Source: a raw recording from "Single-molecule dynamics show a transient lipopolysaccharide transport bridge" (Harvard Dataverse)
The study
The authors label one subunit at a time (LptA, B, C, D or E) of the machine that carries LPS from the inner to the outer membrane and film single molecules in bacteria, inferred to be live Escherichia coli. Some strains carry arabinose-inducible extra proteins; other recordings use LpxC inhibition.

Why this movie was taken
It is one of several control recordings, to compare with induced cells. The cells carry inducible extra wild-type LptC, but no arabinose was given. Yellow to white is labelled LptC, the subunit anchored in the inner membrane (tag and dye unknown), seen by TIRF, which lights only the side of each cell next to the coverslip. Blue is cell bodies from one inverted phase-contrast still taken about 38 s earlier and repeated in every frame; it cannot show change and may be offset. 150 frames, 0.10 s apart, 0 to 15.2 s of a 51 s recording; no stimulus. The view is a spot-rich 30.7 µm crop, 0.080 µm per pixel, smoothed, background-subtracted, fixed contrast, without bleach or drift correction. Spots can vanish by bleaching, blinking or leaving the lit zone; some may be dye on the glass.

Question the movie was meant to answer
How do labelled LptC molecules move in the membrane without induced extra LptC?

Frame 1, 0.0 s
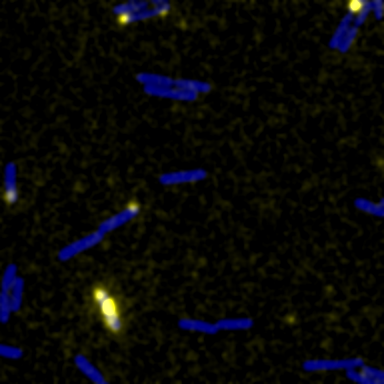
These rod-shaped bacteria, probably E. coli, build their outer surface from LPS made at the inner membrane. From other work, the LptB2FG ATPase pulls LPS out of that membrane and passes it to LptC, whose single transmembrane helix is sandwiched between LptF and LptG (PMC9972910). LPS then moves along periplasmic LptA to LptDE in the outer membrane. An LptC joined into such a bridge should be held nearly still, as happens to the inner-membrane protein TolA when a colicin ties it to outer-membrane proteins (PMC5852019), whereas an unbridged LptC, alone or within LptB2FG, should diffuse through the fluid inner membrane. Movement can therefore report assembly. Extra unlabelled LptC could compete for partners, so this uninduced strain gives the baseline, apart from any leaky expression.

Detectable labelled LptC is sparse now: most cells show no clear spot, and a few carry one or two compact spots, mainly near their poles. This suits single-molecule tracking, although labelling and the thin TIRF zone leave much LptC unseen. One cell differs, with an intense patch near its middle, a smaller focus toward one pole and a haze along its body. It probably holds many labels, perhaps through clustering, high expression or dye uptake by a damaged cell, so it may not represent single bridges. One frame cannot separate bound from diffusing molecules; persistence and displacement will test that.

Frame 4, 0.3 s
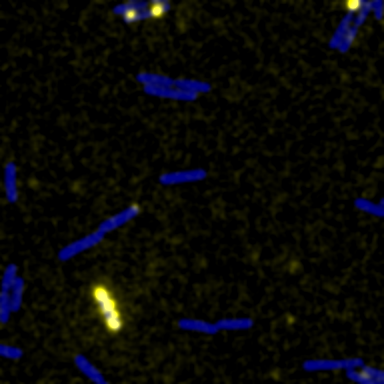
LptC is mobile in at least some of these cells. In the pair at the top edge, two labelled LptC spots move inward from opposite ends by roughly half a micrometre in 0.3 s. That speed suits an unbridged protein diffusing in the fluid inner membrane better than one coupled to the outer membrane. The inner spot also brightens, perhaps because it reaches membrane closer to the coverslip. A spot off the cells stays put, which argues against stage drift.

The bright cell's central patch stretches, then breaks into several foci reaching both poles, so a fixed LptC cluster now looks unlikely. Its many labels probably move and overlap, although hops above a micrometre between frames would be fast for membrane diffusion, so molecules entering the lit zone or soluble label could contribute.

LptC at the tip of the long, constricted cell stays in place but dims. It may be bridged or merely confined by the pole. The left cell's spot vanishes within 0.2 s, which could be bleaching, blinking or exit.

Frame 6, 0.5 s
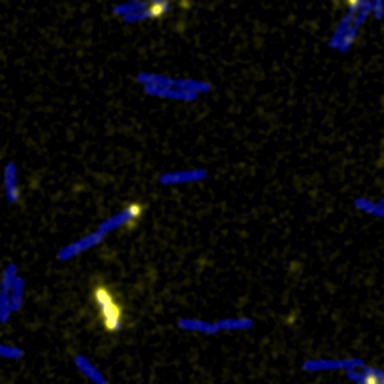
Labelled LptC now shows two behaviours: some spots hold position while others keep moving. In the top pair, the inner spot, mobile before, stays within about a tenth of a micrometre for 0.2 s. It may have joined a bridge or met slower membrane, but a diffusing molecule can also pause this briefly by chance. Its partner is gone by 0.4 s, through bleaching, blinking or leaving the lit zone.

LptC at the tip of the long cell brightens again in place, so its earlier dimming was not bleaching of a single label. It may blink or circulate on the curved polar membrane, unless another molecule arrived; prolonged stillness would favour a bridge.

In the lower corner, a diffuse signal shifts and sharpens into a bright spot, probably as LptC diffuses into the lit zone. The bright cell's foci merge into a continuous band, again arguing against a fixed cluster, though crowding hides individual paths.

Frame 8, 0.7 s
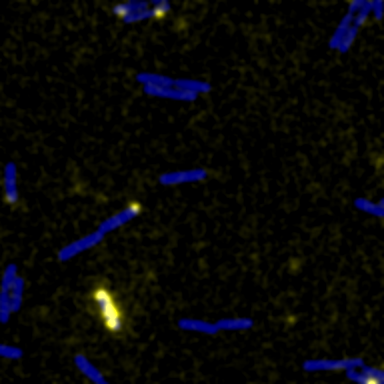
Labelled LptC that looked parked is moving again, so apparent stillness over 0.2 s is weak evidence for a bridge. In the top pair, the inner spot shifts 0.3 to 0.4 µm and dims, which favours a chance pause in slow inner-membrane diffusion over lasting capture by LptA and LptDE. A spot also appears at 0.7 s at the opposite end of the pair, but on the pole of the neighbouring cell rather than on the cell whose spot vanished at 0.4 s. Membrane proteins do not pass between separate cells, so this is probably a different LptC, and the lost one may have bleached, blinked or left the lit zone.

LptC at the long cell's tip stays at the pole but shifts by roughly 0.2 µm and dims. An off-cell spot barely moves, so drift is unlikely. This LptC may be an unbridged molecule exploring the curved cap, but localisation error or movement of the cell tip could also contribute.

The bright cell's LptC signal again redistributes between its middle and poles, consistent with many overlapping mobile labels.

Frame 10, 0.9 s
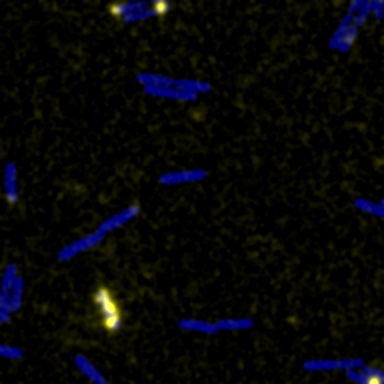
Unbridged LptC continues to explore the inner membrane in the top pair: one spot on each neighbouring cell moves about half a micrometre in 0.2 s and brightens, one outward toward its pole and the other across the cell width. Their different directions, with an off-cell spot nearly still, argue against drift. Such a step implies very roughly 0.3 to 0.4 µm²/s, at the fast end because these are conspicuous steps. In other work two single-helix proteins of the E. coli inner membrane averaged about 0.13 and 0.4 µm²/s (PMC4276291), so this is plausible for unbridged LptC and fast for one coupled to LptDE.

LptC at the long cell's tip drops to a faint trace within 0.1 s and has not clearly recovered by 0.9 s. The abrupt loss suits bleaching or blinking, though it could have left the lit zone, so whether it was bridged stays unresolved.

The lower-corner LptC stays bright and shifts only about 0.2 µm, making it a candidate for slower or confined motion, but the crop edge cuts it off. In the bright cell, LptC fades at one pole while its central foci rearrange, still consistent with many mobile labels.

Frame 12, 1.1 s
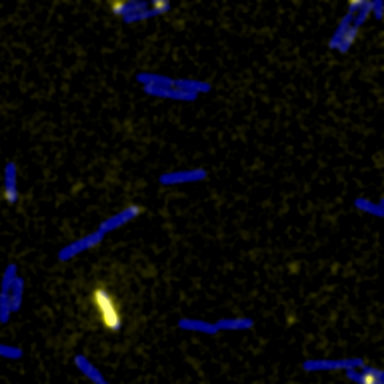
LptC in the lower-corner cell is more mobile than I judged at 0.9 s: it moves in two successive steps by about 0.4 µm in 0.2 s, so it no longer looks like a candidate for slow or confined motion. That fits unbridged LptC diffusing in the inner membrane better than LptC held through LptA to LptDE.

In the top pair, both LptC spots shift by 0.2 to 0.4 µm. They dim sharply at 1.0 s, then partly recover, and the lower-corner spot dims then too. The bright cell and the dye spots off the cells show no such dip, so the lighting did not change; each LptC probably blinked or moved away from the glass, and the coincidence is chance. Dimming therefore need not mean unbinding or bleaching.

Faint LptC signal is again visible near the left cell's pole. Its earlier disappearance may therefore have been blinking or exit from the lit zone, unless this is another molecule. The long cell's tip stays too dim to judge.

The bright cell's signal splits into two masses, then rejoins within 0.1 s, consistent with many overlapping mobile labels.

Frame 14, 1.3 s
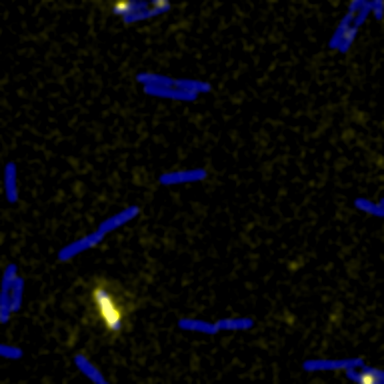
Labelled LptC continues to alternate between steps and brief pauses, without showing lasting capture by a bridge. In the top pair, the outer spot moves about 0.25 µm inward from its pole in 0.1 s and brightens, then stays nearly still for the next frame. Its partner dims over the same interval, so a shared lighting change cannot explain both; each molecule probably changes its depth in the lit zone or blinks independently.

The lower-corner LptC, which took large steps before, now shifts only about 0.1 µm, close to localisation error. It could have met LptA-LptDE, but earlier pauses this short ended in renewed movement, so a chance pause in diffusion is equally likely.

The left cell's faint LptC fades away again, while the long cell's tip remains too dim to judge. In the bright cell, LptC withdraws from one pole and a bulge forms on one flank, as overlapping mobile labels would do.

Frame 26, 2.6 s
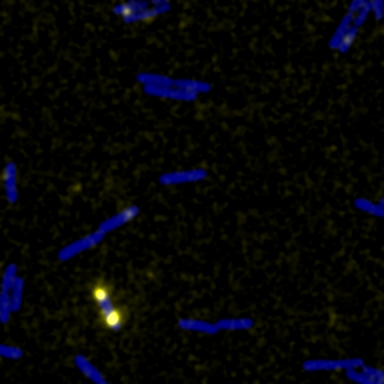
LptC behaves differently from cell to cell. In the top pair, a faint LptC appears near the far end of one cell at 2.1 s and moves about 0.9 µm along it by 2.6 s, a clear case of unbridged diffusion, while on the neighbouring cell the outer LptC drifts inward by roughly 0.7 µm after 1.9 s. At the long cell's tip, LptC brightens by 2.1 s, then moves about half a micrometre inward by 2.6 s, also favouring diffusion.

The lower-corner LptC instead holds nearly still, dims in place by 2.0 s, flares at the same place at 2.2 s and is lost by 2.4 s. That in-place return suits blinking of one held molecule, though it does not prove a bridge. In an upper-right cell, a faint LptC visible since the start keeps wandering within about 0.3 µm, slower than the others.

In the bright cell, one pool shifts between mid-cell and one pole, then the middle clears by 2.6 s. The focus near the opposite pole stays within about 0.3 µm, so my earlier dismissal of a fixed cluster was too broad: some LptC may be held, aggregated or trapped there.

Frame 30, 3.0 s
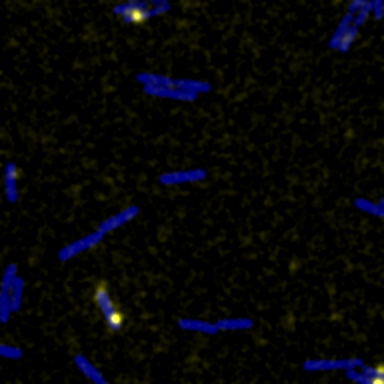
LptC in the top pair makes the longest run so far. The molecule that set out from the far end of its cell at 2.1 s keeps moving inward, another 0.9 µm by 3.0 s, brightening as it goes; about 1.8 µm in 0.8 s along one cell fits only an unbridged protein in the fluid inner membrane. It is the one spot left at 3.0 s, since the outer LptC, which lies on the neighbouring cell and stays near its pole from 2.7 to 2.9 s, disappears.

LptC in the left cell crosses from one flank to the other, roughly 0.7 µm in 0.4 s; it brightens near the cell midline and dims again at the far flank by 3.0 s. That suits a diffusing molecule passing through the membrane nearest the glass, so this cell's earlier fading was probably exit from the lit zone rather than bleaching.

In the bright cell, both LptC foci hold position within about 0.25 µm while losing signal, the weaker one almost disappearing by 3.0 s. This resembles label-by-label bleaching of a held or polar-trapped group better than dispersal, though blinking could contribute. LptC reappears in the lower corner at 2.9 s.

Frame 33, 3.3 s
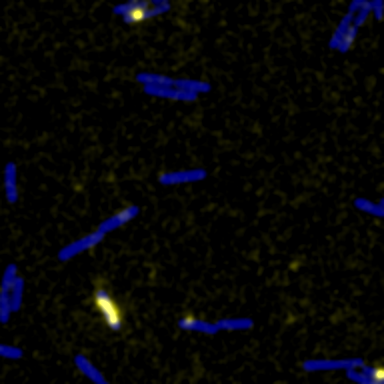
LptC in the bright cell recovers rather than running down, so my 3.0 s reading of label-by-label bleaching now looks wrong. A weak focus brightens at the depleted pole by 3.1 s, another appears near mid-cell at 3.2 s, and by 3.3 s a strong band about 1.5 µm long joins the middle to the old focus. LptC probably re-enters the lit membrane from the upper side, or dark labels switch back on. One molecule covering that length within a frame would be too fast for a membrane protein, so many overlapping labels or some soluble label are likelier. The persistent focus stays at the band's end, so a held pool remains possible but can no longer be isolated.

In the top pair, LptC stays within about 0.1 µm for 0.3 s, a pause like earlier ones. The left cell's LptC fades at its flank, fitting exit from the lit zone. A spot appears near one pole of another constricted cell only at 3.3 s, so its mobility is unknown.

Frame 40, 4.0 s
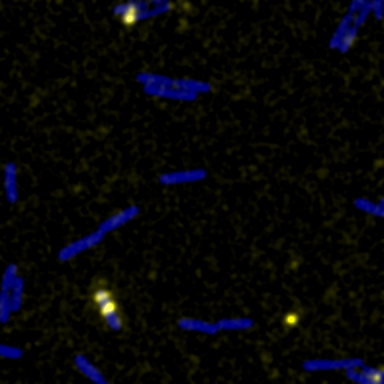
LptC in the lower-corner cell becomes strikingly still: from 3.5 s it stays within about 0.06 µm to 4.0 s, about as still as bright dye fixed to the glass. A free molecule would typically wander about half a micrometre in that time, so this is a better bridge candidate than earlier pauses, though a trap or stuck dye could mimic it.

In the top pair, LptC pauses until about 3.5 s, then moves roughly 0.8 µm toward its cell's outer pole, so its pause was not lasting capture. A second LptC on the neighbouring cell soon overlaps it, so their identities become uncertain. LptC shows briefly at the left cell's cap from 3.5 to 3.7 s.

LptC in the bright cell looks more mobile than a held polar pool would be. The band splits by 3.4 s, becomes three foci by 3.7 s, and the poles clear in turn; only a mid-cell focus stays roughly in place. Many mobile or blinking labels could produce this.

LptC near the other constricted cell's pole disappears by 3.5 s. At 4.0 s the faint off-cell spot flares about fivefold in place, probably glass-bound dye, a reminder that sudden brightness need not be new LptC.

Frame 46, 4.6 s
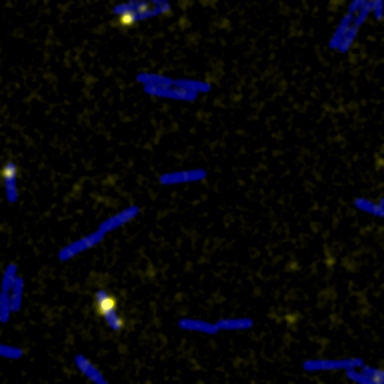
Labelled LptC again behaves differently from cell to cell. The lower-corner LptC keeps its still position until 4.3 s, about 0.8 s in all, then fades over two frames and glows weakly near the same place at 4.6 s. Fading without travel suits bleaching or blinking of a held molecule better than release from a bridge.

In the left cell, LptC appears at the pole by 4.2 s, moves inward by about 0.9 µm until 4.4 s, then partly returns by 4.6 s, as an unbridged molecule diffusing in the inner membrane would. In the other constricted cell, LptC emerges near one pole at 4.1 s, stays within roughly 0.4 µm, then vanishes abruptly after 4.5 s; it may be bridged or confined by the cap.

The bright cell's LptC leaves one pole by 4.2 s, while its mid-cell focus shifts by only about 0.3 µm and a weaker focus holds near the opposite pole for 0.5 s. This revives the possibility of a slow or clustered pool, though overlapping labels can mimic one.

The presumed glass-bound dye fades, flares and fades in place. If LptC carries the same dye, brightness changes alone need not mean exit from the lit zone or unbinding.

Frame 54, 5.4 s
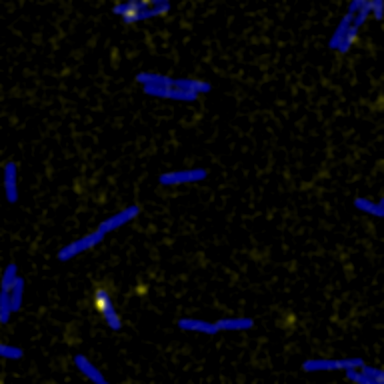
LptC in the top pair now shows the clearest switch between still and mobile. At its cell's pole it stays within about 0.06 µm from 4.4 to 5.1 s, as still as bright dye fixed to the glass, then moves roughly 0.4 µm by 5.3 s and dims as it crosses the cell by 5.4 s. A diffusing molecule is unlikely to linger so exactly for 0.7 s, so if this is one molecule it probably left a short-lived anchor, perhaps a bridge or a polar trap; stuck dye would not move off.

LptC in the bright cell looks like a slow or clustered group losing detectable labels. Its weak polar focus, held in place through 4.9 s, is gone by 5.0 s, then the shoulder beside the main focus disappears by 5.3 s and the main focus shrinks, shifting only about 0.5 µm toward one flank. Bleaching or blinking would suffice, but earlier recovery here warns against calling the loss permanent.

The left cell's LptC moves inward from its pole, almost vanishes at 5.0 s, reappears farther in at 5.1 s, then fades, fitting diffusion round the membrane or blinking.

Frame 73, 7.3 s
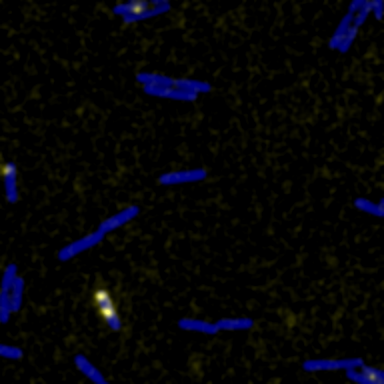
LptC in the left cell behaves like an unbridged inner-membrane protein. A spot visible on one flank by 6.3 s crosses to the other by 6.7 s, moves about 0.7 µm toward the pole by 7.0 s and reaches the flank beside the cap by 7.3 s. If this is one molecule, its displacements imply roughly 0.2 to 0.3 µm²/s.

The bright cell regains signal by 6.0 s, so the label loss I described at 5.4 s was not lasting; dark labels or LptC from outside the lit zone probably returned. Its main focus stays within about 0.25 µm from 5.7 to 6.7 s, but by 7.3 s the signal lies in two foci over a micrometre apart, which makes one fixed cluster unlikely.

Lower-corner LptC moves about 0.5 µm and partly back between 5.7 and 6.3 s, then is lost by 6.7 s. The faint LptC in the upper-right cell, which had wandered within about a third of a micrometre for 6 s, is also lost after 6.4 s; it moved too much for fixed dye, so it may be LptC in a slow or confined complex. Two bright spots in the top pair are also gone by 6.3 s; a fainter one present later may be a different molecule.

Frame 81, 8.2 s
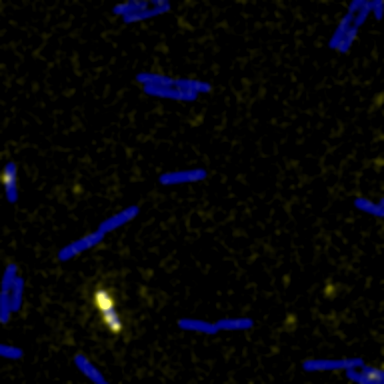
LptC in the lower-corner cell now gives the longest candidate for bridge capture so far: a spot that appeared at 7.1 s stays within about 0.1 µm through 8.2 s, at steady brightness. At the roughly 0.2 µm²/s estimated earlier, a free molecule would typically wander about 0.9 µm in that time, so a chance pause is unlikely. Coupling through LptA to LptDE would hold it this way, but a trapped molecule or dye stuck to the glass could too. It lies about 0.4 µm from the place held at 3.5 to 4.3 s, so this is not simply the same fixed label returning.

The left cell's LptC moves freely instead. It disappears by 7.7 s, returns on one flank at 7.9 s, crosses about 0.6 µm to the other by 8.1 s, then slows. In the top pair, LptC shifts 0.2 to 0.3 µm between frames until 7.6 s, jumps about 0.4 µm at 7.7 s and is lost by 7.9 s.

The bright cell regains LptC at its empty pole by 7.7 s, while most signal shifts toward the opposite pole by 8.2 s, again suggesting many mobile or blinking labels.

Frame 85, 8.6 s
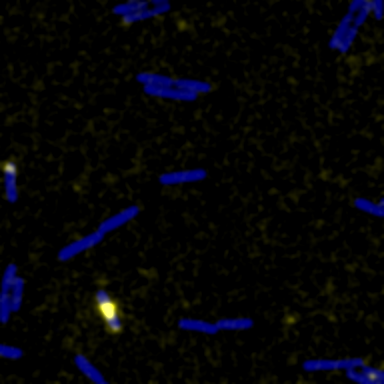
LptC in the lower-corner cell remains held, strengthening the case for bridge capture: its spot stays within about 0.1 µm through 8.6 s, now about 1.4 s in all, when free diffusion at the earlier estimate would typically carry it about 1 µm. Yet an off-cell spot is equally still over this interval, so dye on the glass beneath the cell remains an alternative.

LptC in the left cell ends its brief slowing. From 8.3 s it crosses from the flank to the midline, then heads for the pole, about 0.8 µm in 0.3 s, with the largest step last. This suits an unbridged inner-membrane molecule.

In the bright cell, LptC brightens near the lower pole at 8.3 to 8.4 s, then both polar signals fade, leaving one compact mid-cell mass by 8.6 s. Many mobile or blinking labels could do this; it need not mean molecules gathered there.

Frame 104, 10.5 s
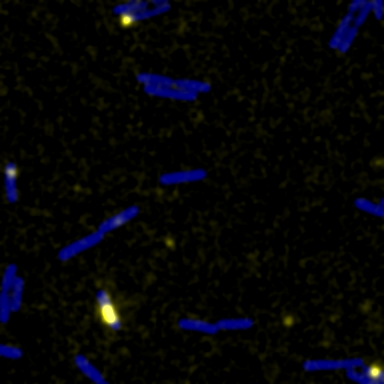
LptC in the lower-corner cell ends its long still period. The held spot keeps its place until 8.7 s, about 1.6 s in all; then the signal more than doubles and shifts about 0.3 µm by 8.9 s, moves back and nearly vanishes by 9.2 s. The LptC may have left a bridge and come closer to the glass, or a second molecule may have passed over it. Bright signal returns about 0.4 µm away by 9.9 s and resolves into two spots by 10.1 s, so at least two LptC are present; one compact spot remains by 10.5 s. Identities across the gap cannot be settled.

The left cell's LptC stays near its cap while fading from 8.7 to 9.2 s, returns there by 9.9 s and moves inward by 10.2 s, fitting diffusion out of and back into the lit zone, or blinking. LptC flashes at one pole of the top pair at 8.7 s, brightens there again at 10.1 s and shifts about 0.3 µm by 10.5 s.

In the bright cell, outlying LptC foci come and go, but the main mass stays within roughly 0.3 µm of one place from 9.6 s. This suits a slow or clustered core among mobile labels, although overlap could mimic it.

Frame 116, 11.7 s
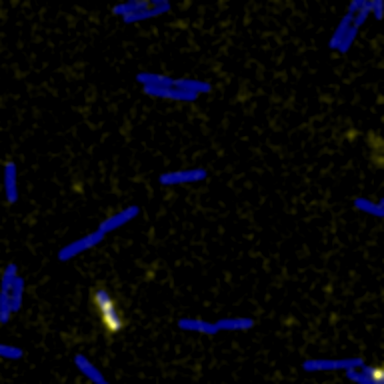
The bright cell's LptC core breaks up, so the slow or clustered core I proposed at 10.5 s now looks unlikely. Its signal lengthens toward the depleted pole by 10.9 s and fills most of the cell by 11.1 s. It then dims and separates into a mid-cell and a polar focus, leaving the former core's centre weak by 11.7 s. Many mobile labels spreading apart would do this, with bleaching, blinking or exit from the lit zone removing signal.

Lower-corner LptC slows: it moves about 0.3 µm by 10.9 s, then keeps shifting within a region about 0.3 µm across to 11.7 s. That is several times looser than the still spots seen earlier, so it looks like slow or confined motion rather than firm capture.

The top pair's LptC stays within about 0.15 µm at its pole, then disappears by 11.0 s. This is almost the place where LptC was held at 4.4 to 5.1 s, which hints that the pole itself traps LptC or dye. The left cell's LptC vanishes and reappears about 0.6 µm away at the cap before fading, again fitting diffusion or blinking.

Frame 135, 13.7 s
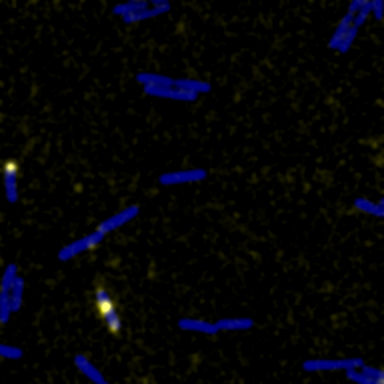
The lower-corner LptC resumes moving: it shifts about 0.7 µm by 12.0 s, returns most of the way while dimming by 12.3 s, and is gone by 12.6 s. The slowing I described at 11.7 s was therefore not lasting capture, if this is the same molecule. A nearly still off-cell spot argues against drift.

The left cell's LptC shows weakly at the cap at 12.3 s, fades, then brightens there by 13.4 s and shifts only about 0.15 µm by 13.7 s. Its positions at successive returns differ by 0.2 to 0.4 µm, so they suit diffusion round the curved pole, or several molecules, better than one held molecule blinking.

In the bright cell, LptC leaves the lower pole by 12.3 s and the upper pole lights up by 12.6 s. A mid-cell focus persists, wandering up to 0.6 µm, then stays within about 0.2 µm from 13.1 s and brightens. Mobile or blinking labels remain likelier than one fixed cluster.

Faint LptC lingers beside the long cell's constriction from 12.5 to 13.4 s, wandering a few tenths of a micrometre. That could be slow diffusion or brief retention at the division site; one weak spot cannot say. In the top pair, LptC stays within about 0.15 µm from 12.8 to 13.2 s, then fades.

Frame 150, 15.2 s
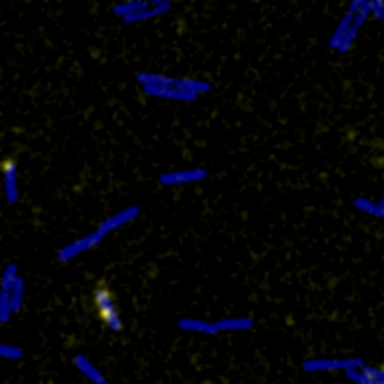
LptC at the left cell's cap stays within about 0.1 µm from 13.7 to 14.9 s, and has been nearly still since 13.4 s, with no more jitter than bright dye fixed to the glass. My 13.7 s preference for diffusion round the pole is therefore weaker for this spot: a molecule roaming the curved cap should wander more widely than this. Capture through LptA by LptDE would hold it this way, although a polar trap or dye on the glass could too. By 15.2 s it dims and shifts about 0.2 µm, which could be release or poorer localisation.

In the top pair, LptC appears by 13.9 s, brightens, then moves about 0.7 µm as it dims, comes partly back, and is gone by 14.9 s, as a diffusing molecule would.

The bright cell's mid-cell focus does not last: signal strengthens at the lower pole by 14.2 s, is weak throughout by 14.7 s, then returns at mid-cell and the upper pole, again suggesting many mobile or blinking labels.

Without induction, LptC thus appears to mix diffusion with second-long pauses; these few spots cannot give a bound fraction.

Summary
Gram-negative bacteria probably move LPS from the inner to the outer membrane through a protein bridge: LptB2FG extracts it, and LptC passes it through LptA to LptDE. LptC in a bridge should barely move, whereas unbridged LptC should diffuse. Here labelled LptC was sparse, and most cells showed no clear spot. In the top pair one LptC ran about 1.8 µm along its cell from 2.1 to 3.0 s; what is probably the same molecule then held still at the pole from 4.4 to 5.1 s and moved off again. LptC in the left cell crossed between flanks from 6.3 to 7.3 s, and a spot at its cap stayed still from 13.4 to 14.9 s. Lower-corner LptC moved by 1.1 s, held still at 3.5 to 4.3 s and, at another place, 7.1 to 8.7 s, with mobile spots between and after. A faint LptC in an upper-right cell wandered slowly within about 0.3 µm until 6.4 s. One heavily labelled cell rearranged its signal throughout and lost more than half of it by 15.2 s, with bleaching a likely contributor.

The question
The movie answers this partly. Without induction, visible LptC mixes diffusion with pauses up to about 1.6 s. Averaged over trackable spots outside the heavily labelled cell, held ones included, displacements grow at about 0.1 µm²/s; the freest reach 0.2 to 0.3. Two single-helix inner-membrane proteins measured elsewhere gave about 0.13 and 0.4 µm²/s (PMC4276291). Mobility shows best at 2.1 to 3.0 s (top pair) and 6.3 to 7.3 s (left cell). The best candidates for bridged LptC are at 3.5 to 4.3 and 7.1 to 8.7 s (lower corner), 4.4 to 5.1 s (top pair) and 13.4 to 14.9 s (left cap). Stillness alone does not identify a bridge: polar trapping or dye on the glass is just as still. Two other uninduced recordings also show this mix of diffusion and second-long holds. Short, interrupted tracks give no bound fraction, and any effect of extra LptC needs a full comparison with the induced recordings.

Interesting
1. LptC may switch between held and mobile states within seconds. The top-pair spot ran along its cell, paused, moved, held still for 0.7 s and moved off, which stuck dye would not do. Bridges may be short-lived. Confidence is low to moderate, because a second LptC overlapped it near 4 s. Two-colour tracking with LptD, and a bridge-defective LptC, would test it.

2. LptC often appeared and lingered near poles: it held still at the left cap, and paused twice at nearly the same pole in the top pair. This could mean polar trapping or simply motion confined by the curved cap. Confidence in the pattern is moderate, and in its cause low. Compare many tracks with simulated diffusion on a rod under TIRF, and with an unrelated single-helix protein.

3. The bright cell's signal shifted over a micrometre between frames, faster than one membrane protein should move. It may hold many overlapping or blinking labels, or soluble label in a damaged cell. The heterogeneity is clear; its cause is not. A viability dye, an untagged strain and photobleaching recovery would separate these.

